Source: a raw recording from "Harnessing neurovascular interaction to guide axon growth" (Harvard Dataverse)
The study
The authors grow microvessels from human brain endothelial cells (hCMEC/D3) and brain pericytes in collagen/hyaluronan gels, with or without interstitial flow, and study their alignment, their barrier and their relation to growing axons. No neurons or axons are described in this assay.

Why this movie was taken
It is one of many stage positions recorded for the barrier assay, in which 4-kDa FITC-dextran is perfused through the gel, outside the vessels, with or without 10 U/mL thrombin. The file name says static (read as grown without flow) and names no thrombin; day 5 per the paper. Fields were not chosen for content, may overlap and need not contain a lumen. Live single confocal plane, one 488 nm channel in grey: GFP pericytes (bright cells) and dextran (diffuse) share it; endothelial cells are unlabelled, and dye-excluding cells or lumens would look dark. 0.82 µm/pixel, about 630 µm across. 72 frames, 60 s apart: frames 1-60 are 0-59 min; after a pause, frames 61-72 are about 65.3-76.4 min. Perfusion onset and pump rate are unrecorded. Fixed contrast, gamma 0.7, smoothed, not registered: drift can shift cells or take them out of the plane.

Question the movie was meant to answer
How does dextran signal change over time in the gel and inside any vessel lumens, and do the two differ?

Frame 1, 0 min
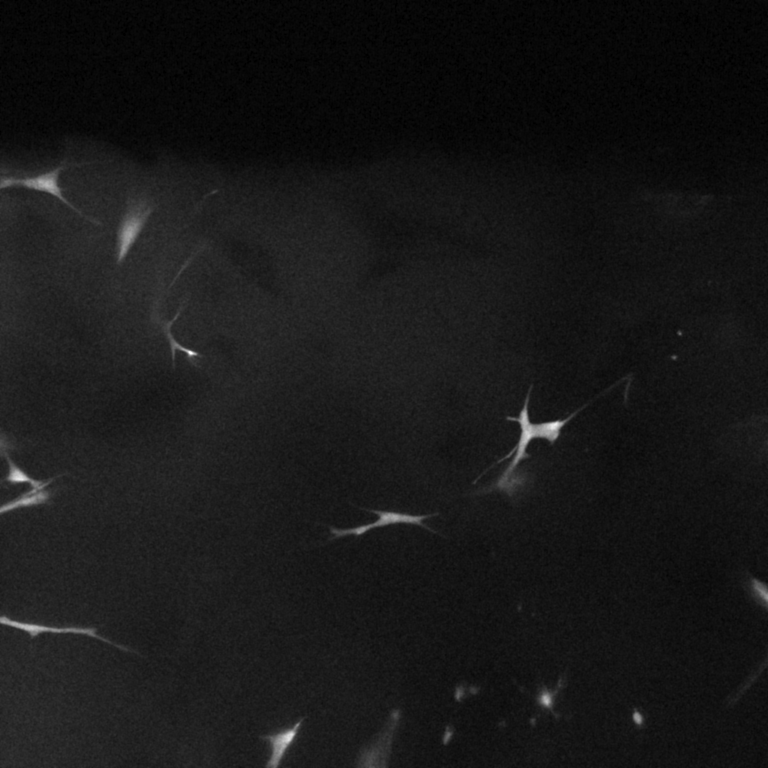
This gel models the brain microvessel wall: endothelial cells assemble into tubes within collagen/hyaluronan, and pericytes settle on or between them. In brain capillaries, tight junctions seal the endothelium and pericytes help maintain that seal. Here 4-kDa dextran, small enough to move readily through a hydrated matrix, is supplied outside the vessels, so the test runs inward: a tight endothelium should keep a lumen darker than the gel around it, while a leaky one should let the lumen catch up. Thrombin, which loosens endothelial junctions in other work, is not named for this field.

At the start the gel holds only a weak diffuse signal, slightly stronger toward the left, consistent with little dextran having arrived, though autofluorescence and out-of-focus GFP could contribute. The haze stops at a boundary, beyond which the field is nearly black; this is probably the gel's edge against a device wall or dye-free space. Pericytes are sparse, with spindle or branched bodies and long thin processes, as expected of cells gripping matrix; small rounded bright bodies nearby may be debris or cells cut out of plane. Near the boundary, faint elongated, partly branched shadows exclude signal. They could be endothelial cells or lumens, but no wall is resolved, so a vessel is not established.

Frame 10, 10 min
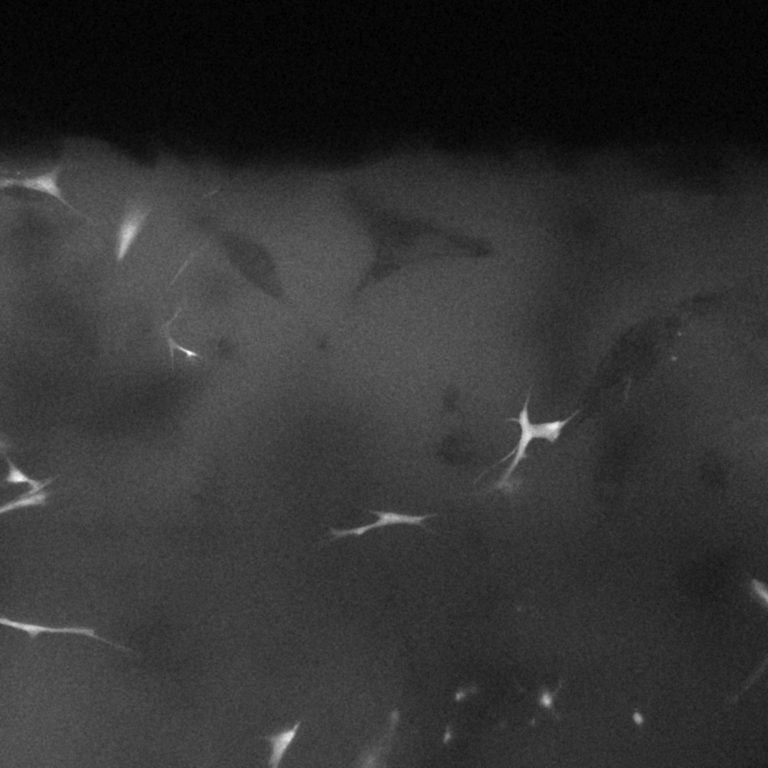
Dextran is now entering the gel and spreading between the cells: the matrix brightens three- to fourfold through about ten minutes, the left and centre ahead of the right, so most of the initial haze can no longer be put down to autofluorescence. A 4-kDa tracer should cross hundreds of micrometres of hydrated gel in this time by diffusion alone, so flow need not be invoked. The region beyond the boundary stays black, which favours an impermeable wall over an open fluid space.

As dye surrounds them, unlabelled structures emerge by exclusion: a spindle and a branched body near the boundary, and a long shadow beyond the branched pericyte. The middle of that pericyte's long, thin process loses its GFP contrast along the same track. Rising dye could hide a dim process, or the plane could have shifted; the overlap does not prove contact with an endothelial structure. The dark interiors brighten almost as much as the gel and stay only slightly darker, which out-of-plane dye could explain as well as entry. Intact cell membranes would also exclude dextran, so these may be solid cells rather than sealed lumens. The pericyte bodies hold their shape.

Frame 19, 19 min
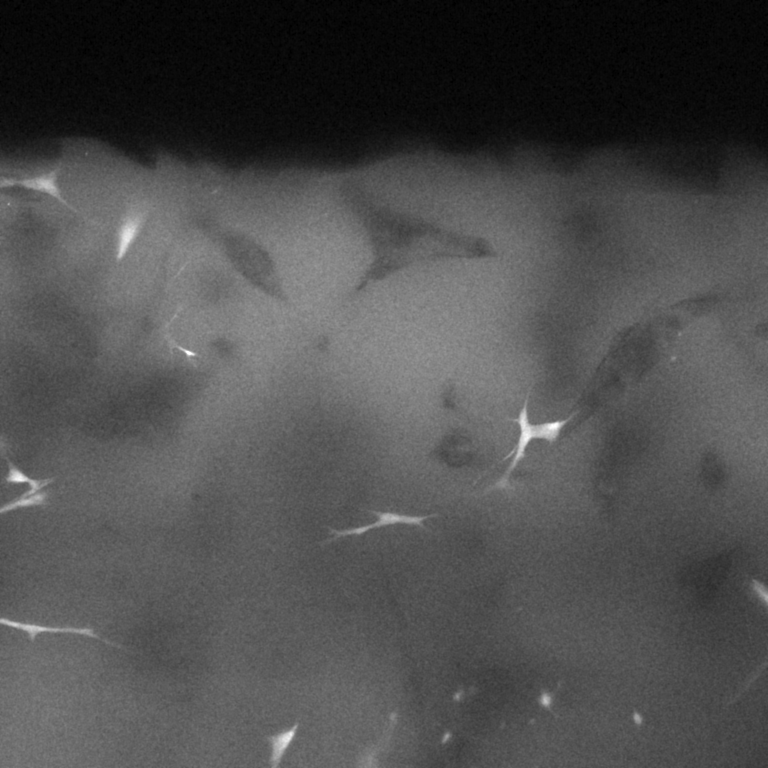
Dextran keeps loading the gel without a plateau. The clear zone and the right side both about double, and the right keeps about half the clear zone's brightness, so its dimness now looks less like late arrival than like poorer light collection or cells above the plane. The left, which loaded first, gains the least, as expected if dye reached it earlier.

The spindle and branched bodies keep their shape and stand out more clearly as dye builds around them. Their interiors also brighten, roughly in step with the gel, without closing the gap. That fits membranes excluding dextran while out-of-plane dye adds a constant share of haze; a slow leak cannot be ruled out. The broad, soft shadows elsewhere are probably cells above or below the plane, and show how much such blur matters here.

The long shadow beyond the branched pericyte now shows a tapered outline and a mottled interior, more like a cell or cell cluster than one clear lumen, although a slight focus shift may have sharpened it. The hooked tip of that pericyte's long process has almost faded into the brighter gel. The pericytes otherwise hold their positions and main branches, with no clear migration or retraction.

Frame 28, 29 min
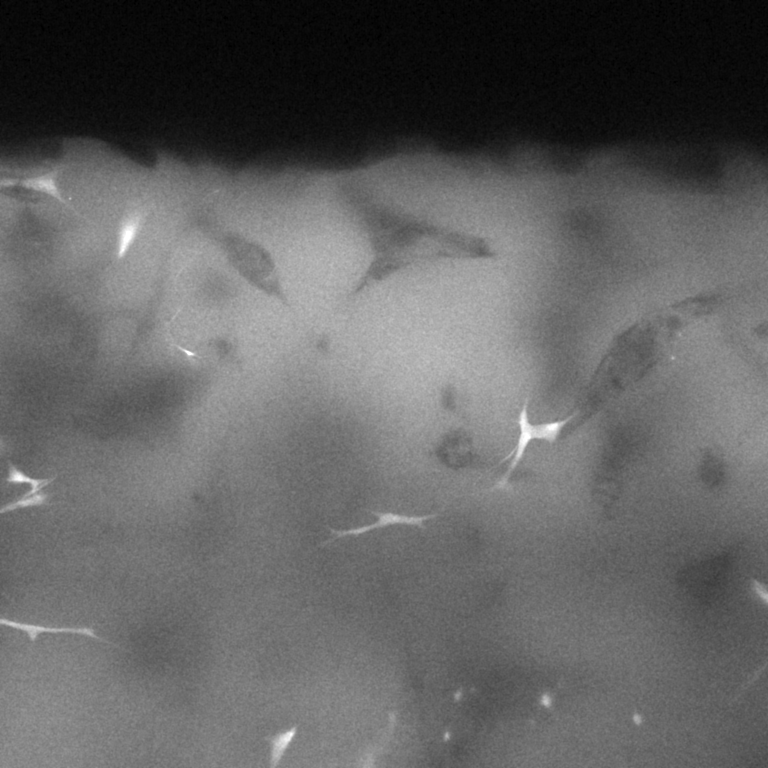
Dextran is still accumulating in the gel at a gradual pace with no plateau, so the matrix has not come to balance with its supply. The gel on the right has brightened too, but the clear zone between the branched body and the branched pericyte remains brightest. Uneven supply could explain that, or cells above and below the plane blocking less light there.

The spindle and branched bodies have kept their outlines and still exclude dye relative to the gel, although their interiors have brightened as well. The spindle now shows a paler, mottled interior inside a darker margin, and a paler wedge lies between the branched body's arms. These could be organelles or thin cell parts with dye-filled gel above or below; neither has the continuous wall that would mark a lumen. Dye uptake or leakage remains possible, but no sudden filling suggests a barrier failing.

The pericytes hold their positions and main branches. Small changes in their fine processes, alongside sharper shadows elsewhere, probably reflect slight focus drift rather than retraction.

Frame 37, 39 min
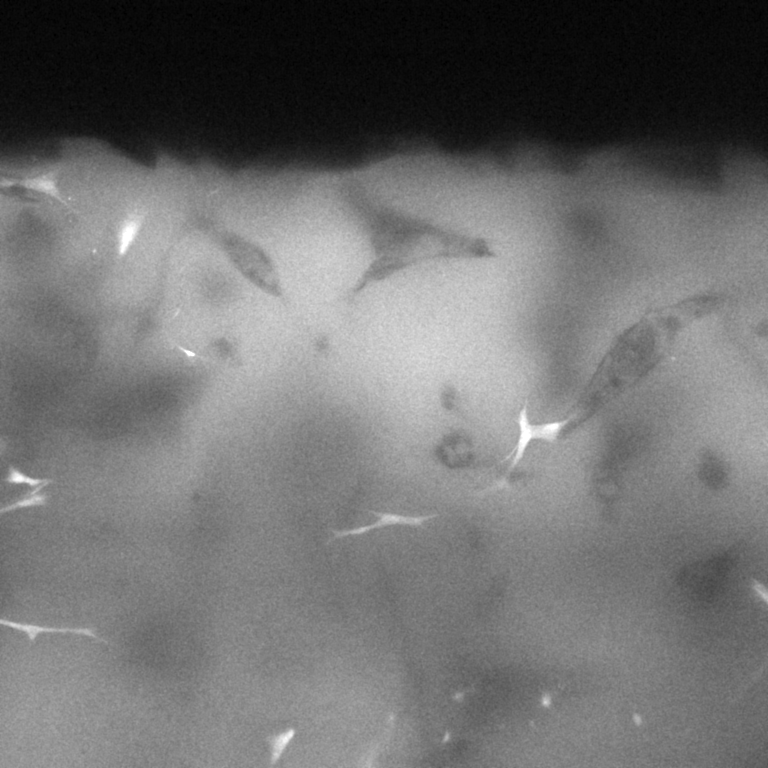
Dextran is still entering the gel faster than it leaves: the matrix brightens by about a fifth across the field, most obviously around the spindle and branched bodies, with no plateau. Both bodies keep their outlines and stay a nearly constant fraction darker than the gel while brightening alongside it, so no compartment fills abruptly. That still fits intact cells under a steady share of out-of-plane dye, though slow entry cannot be excluded.

The tapered structure beyond the branched pericyte now has a crisp edge, a rounded body in its widest part and small dark patches along its length. These look like a nucleus and organelles or vacuoles, favouring a cell or short cord over an open lumen. Nearby, a small round body shows a dark rim around a paler, divided centre. It could be a vacuolated or dying cell, or a small lumen already holding dye; one plane cannot decide.

The branched pericyte's lower process has faded, and a small dark spot sits where its foot first glowed with GFP; another cell's fine process has nearly vanished, while their bodies stay put. Focus drift, bleaching and dye rising around dim, dye-excluding cell parts could all contribute; nothing shows retraction.

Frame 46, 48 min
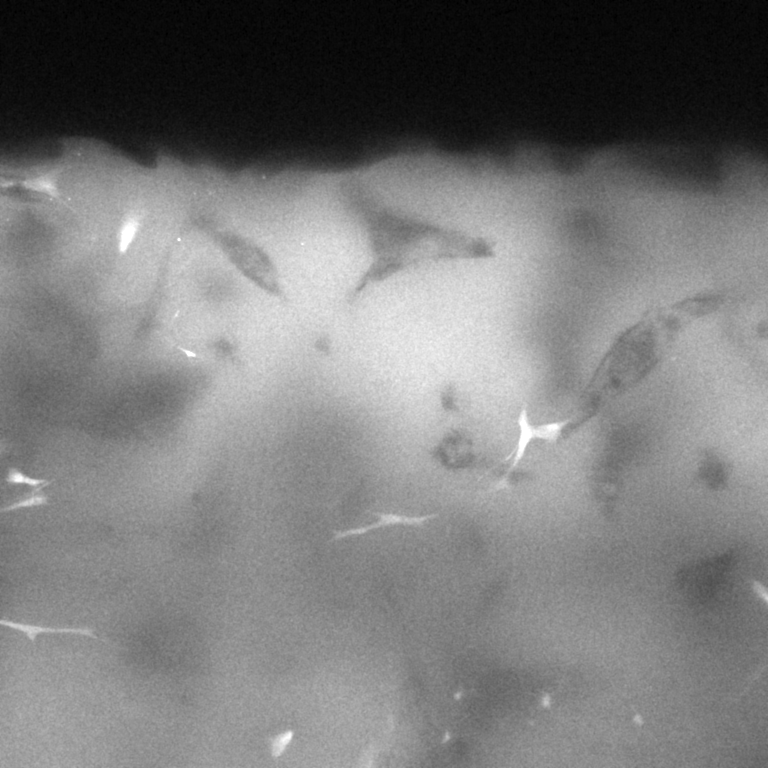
The gel is still gaining dextran, gradually and without a plateau: the matrix brightens a little further, most clearly between the spindle and branched bodies and the branched pericyte. Both bodies hold their outlines and stay darker than the gel while brightening with it. No compartment catches up, so this still fits dye-excluding cells seen through out-of-plane haze, with slow entry not ruled out.

The small round body keeps its dark rim and divided pale centre, and a faint dark strand continues to link it to the dark spot at the foot of the branched pericyte. This stability argues against a cell breaking up during the recording, but a vacuolated cell and a small dye-holding lumen both remain possible. The strand may be a thin cell process or only an overlap in depth. The tapered structure keeps its rounded body and dark patches, with no continuous lumen.

The pericytes stay anchored. The branched pericyte's lower process is still visible, which argues against retraction. A few tiny bright specks shift through the upper gel, probably loose debris or dye aggregates.

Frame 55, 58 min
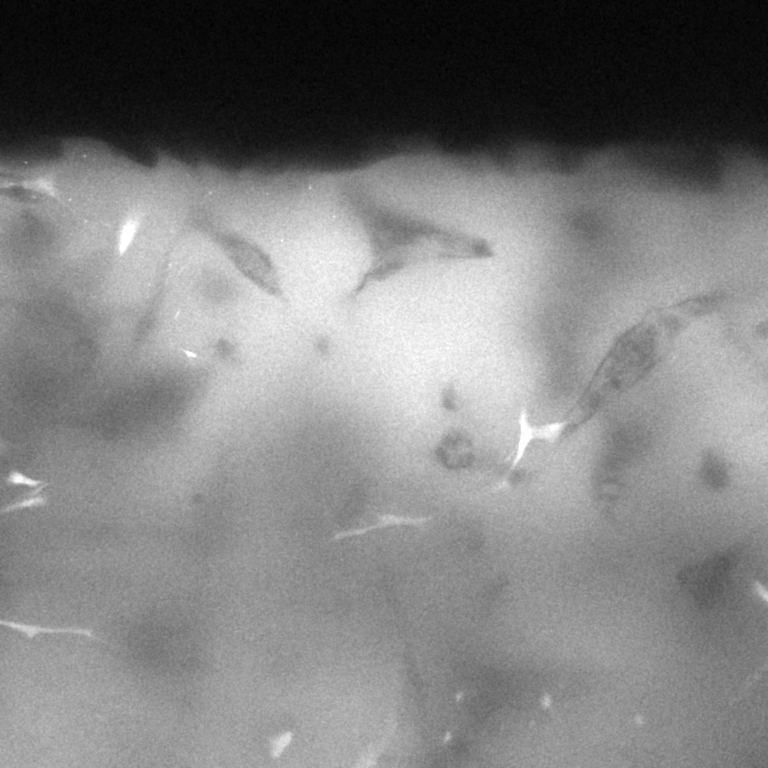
Dextran loading has slowed to a small gain: the gel brightens by about 7-8% in nine minutes, half the previous gain, so the matrix is moving toward balance with its supply but has not reached a plateau. The spindle and branched bodies keep their outlines and stay darker than the gel. After nearly an hour in dye this persistent contrast argues against rapid entry, but it reports exclusion by cells rather than the tightness of a vessel wall.

The small round body still shows a dark rim around divided pale compartments. A second small body, below the shadow beside the branched pericyte, holds a pale spot between darker bands and is also unchanged. Both could be vacuolated cells; neither connects to a visible tube. The dark spot at the foot of the branched pericyte's lower process stands out more clearly. That foot was bright with GFP at the start, so a dim pericyte part could now be showing as a dark, dye-excluding shape, or another cell may lie just behind it.

The tapered structure keeps its mottled, nucleus-like body, and the pericytes stay anchored with their main branches intact.

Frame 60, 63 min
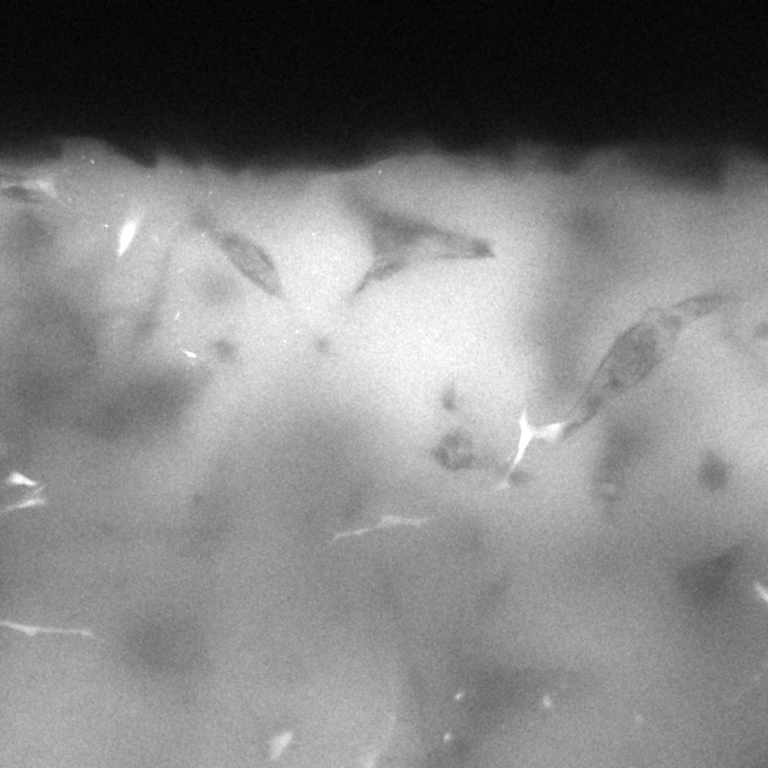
The gel is still taking up dextran slowly: the matrix brightens by about 2-3% over these five minutes, which end just before the recording pause, so it has not yet reached balance. No dark compartment fills. The spindle, branched and tapered bodies all remain darker than the gel, as expected of intact cells shutting out the tracer, so the slowing says little about a vessel wall.

The spindle shows a pale oval inside a darker margin, and the tapered body keeps its rounded inclusion. Both are probably nuclei within cytoplasm, which favours cells over open lumens.

The small round body keeps its rim and divided centre, with the strand toward the branched pericyte, and the banded body below the neighbouring shadow keeps its pale spot. Such steady structure over minutes gives no sign of cells dying or taking in dye. More bright specks now drift through the gel near the boundary, probably loose debris or dye aggregates. The pericytes stay anchored, without visible retraction.

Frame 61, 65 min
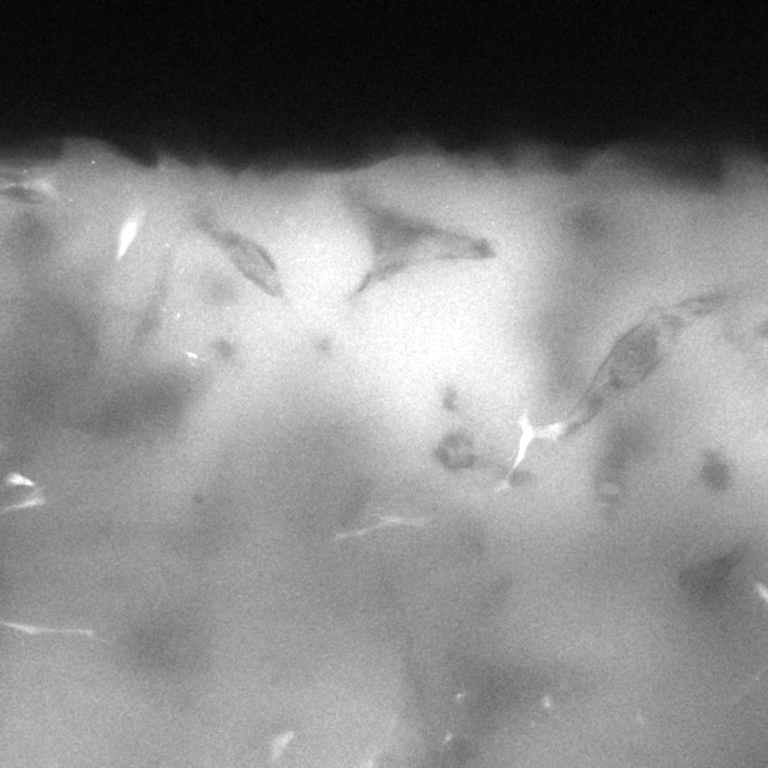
The gel gains about 5% more dextran signal across the recording pause of roughly six minutes, in the left and right gel as well as in the clear zone around the branched body. The gain fits the slow rise before the pause, so the tracer is probably still accumulating as supply slightly exceeds loss; a restart change in illumination cannot be excluded. The branched, spindle and tapered bodies stay darker than this gel and none fills, so they still behave as dye-excluding cells, with no lumen to compare.

The small round body keeps its dark rim and divided pale centre, and the spot near the neighbouring shadow stays banded. Their persistence across the pause fits stable, vacuole-like structures better than a cell breaking up or a compartment filling. The spindle's dark margin looks slightly sharper on one side, with a small sideways shift of the field at the restart, so a small change of plane is likely.

The pericytes stay anchored. The thin pericyte below the round body keeps its main branches, though its signal is now weak against the bright gel.

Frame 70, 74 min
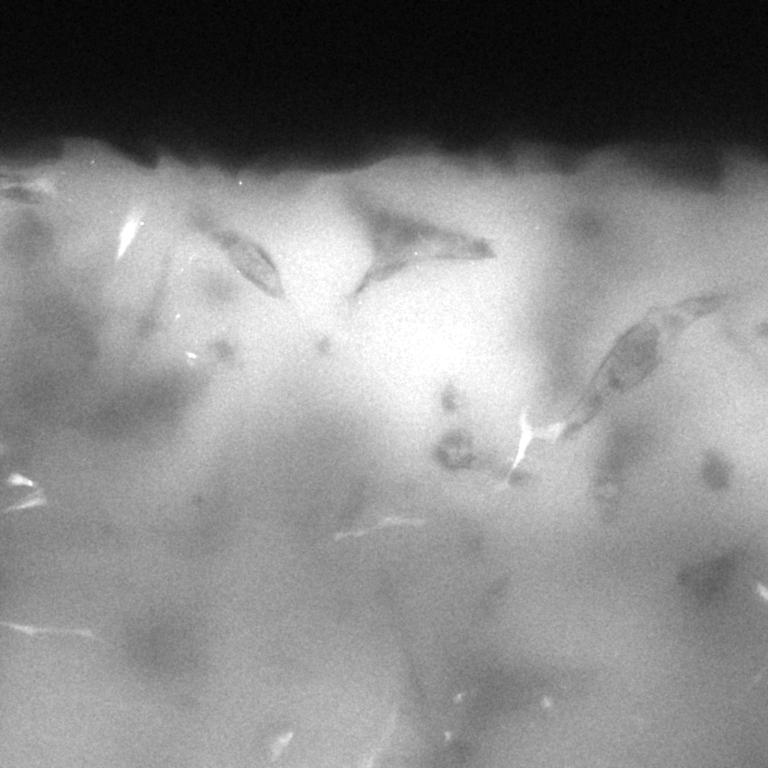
The gel is close to balance with its dextran supply: over nine minutes the matrix brightens little, if at all, with at most a slight gain in the clear zone around the branched body. That zone is near the top of the display range, so a further small rise there could be hidden, but dimmer gel well below the limit is flat too. Uneven brightness persists around broad out-of-focus shadows, which suggests that much of it reflects cells above and below the plane rather than unequal dye supply. Early in this interval the lower gel darkens and its pericytes vanish for a single frame before both return; that is a jump of the imaged plane, not dye loss.

The branched, spindle and tapered bodies keep their outlines and remain darker than the gel. After more than an hour in tracer, this still fits intact cells excluding dextran, with out-of-plane haze lightening them. None shows a continuous wall around a filling space, so this field cannot tell a tight vessel from a leaky one.

The small round body keeps its rim and divided centre. The pericytes stay anchored, without visible migration or retraction of their main branches.

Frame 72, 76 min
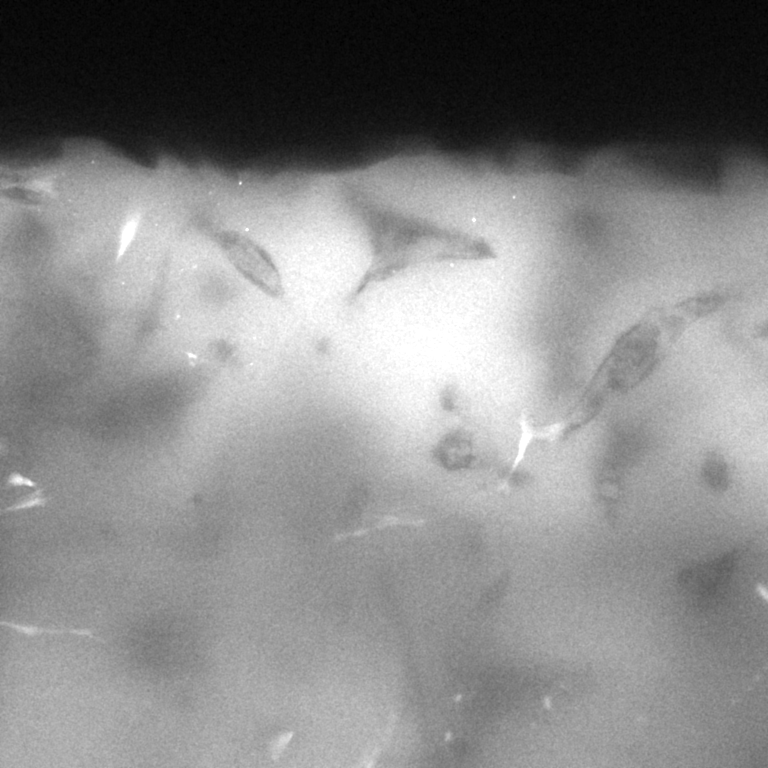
The gel stays close to balance with its dextran supply: over two minutes its brightness changes no more than it flickers between neighbouring frames, so no further loading is evident. The clear zone around the branched body remains near the top of the display range, so a small rise there could still be missed.

The spindle, branched and tapered bodies still exclude tracer, and none fills. The spindle keeps its dark margin around a pale oval, the small round body its rim and divided centre, and the banded body its pale spot. None changes visibly in this interval, which fits stable cell structures rather than compartments taking in dye. The pericytes stay anchored.

Over the whole recording, dextran loaded the gel quickly at first and then slowed, while cell-like bodies stayed darker than the matrix. Without a confirmed lumen, that exclusion probably reflects intact cell membranes and leaves endothelial barrier function untested here.

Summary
This gel models the brain microvessel wall, where endothelial cells should form sealed tubes supported by pericytes. The barrier test supplies 4-kDa dextran outside the vessels, so a tight lumen should stay darker than the matrix. At 0 min the gel holds little signal. By about 10 min dextran is spreading through it, left and centre ahead of the right, at a pace diffusion alone could explain. The gel reaches half its final signal at about 20-24 min. Loading then slows steadily, still adds about 5% across the pause between 59 and 65 min, and is close to balance from 65 to 76 min, although the brightest zone is near the display limit.

As dye surrounds them, a spindle, a branched body and a tapered structure appear by exclusion. Their interiors brighten too but remain darker than nearby gel, which fits intact cells seen through out-of-plane dye. The pericytes stay anchored. Their thin, dim processes fade gradually as the brighter gel lowers GFP contrast; slow focus drift and bleaching may add to this. The small dark bodies keep a stable structure once they are visible.

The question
The movie answers this partly: clearly for the gel, not for lumens. Matrix dextran rises strongly over the first half hour, more slowly to 65 min, and little by 76 min. The dark bodies brighten in step but remain below nearby gel; the tapered structure holds about 85% of its neighbour's signal from about 10 min to the end. The two regions therefore differ, with no catching up. That difference cannot be read as barrier function, because no body shows a continuous wall around a confirmed lumen, and intact cells exclude dextran anyway. Out-of-plane dye, display saturation and focus drift also prevent excluding slow entry. Without a matched thrombin field, no effect of thrombin can be judged.

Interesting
1. The branched pericyte's long process at 0 min overlaps the place where the tapered structure later appears, and fades along that track within about 20 min. Its lower foot, GFP-bright at first, gives way to a dark spot, and in another static field of this dataset a GFP-bright cell also turns darker than the gel. Dark bodies could thus include weakly labelled pericytes as well as endothelial cells; pericyte-endothelial contact, which uses N-cadherin in brain vessels (PMC12255523), is also possible. Confidence is moderate for overlap, low for contact or identity. Test with an endothelial label, z-stacks and basement-membrane or N-cadherin staining.

2. The small round body steadily shows pale compartments inside a dark rim, and the spindle has a pale oval within a dark margin that becomes clear late in the movie. The first may be vacuoles, which form early in lumen formation in other endothelial cultures (PMC7307772), or a dying cell. The second is probably a nucleus, but a small dye-filled lumen remains possible. Confidence is low. Test with nuclear, membrane and viability dyes plus z-stacks, and a second dextran colour added later.

3. Bright specks become more numerous in the upper gel, from one or two per frame at about 30-40 min to about nine after the pause, and most change position between frames, while the lower gel has almost none. They could be dye aggregates or cell fragments, and their movement may reveal open fluid pockets. Confidence is high that they appear, low about their identity. Test with filtered dextran, a dextran-free control and fast particle tracking.

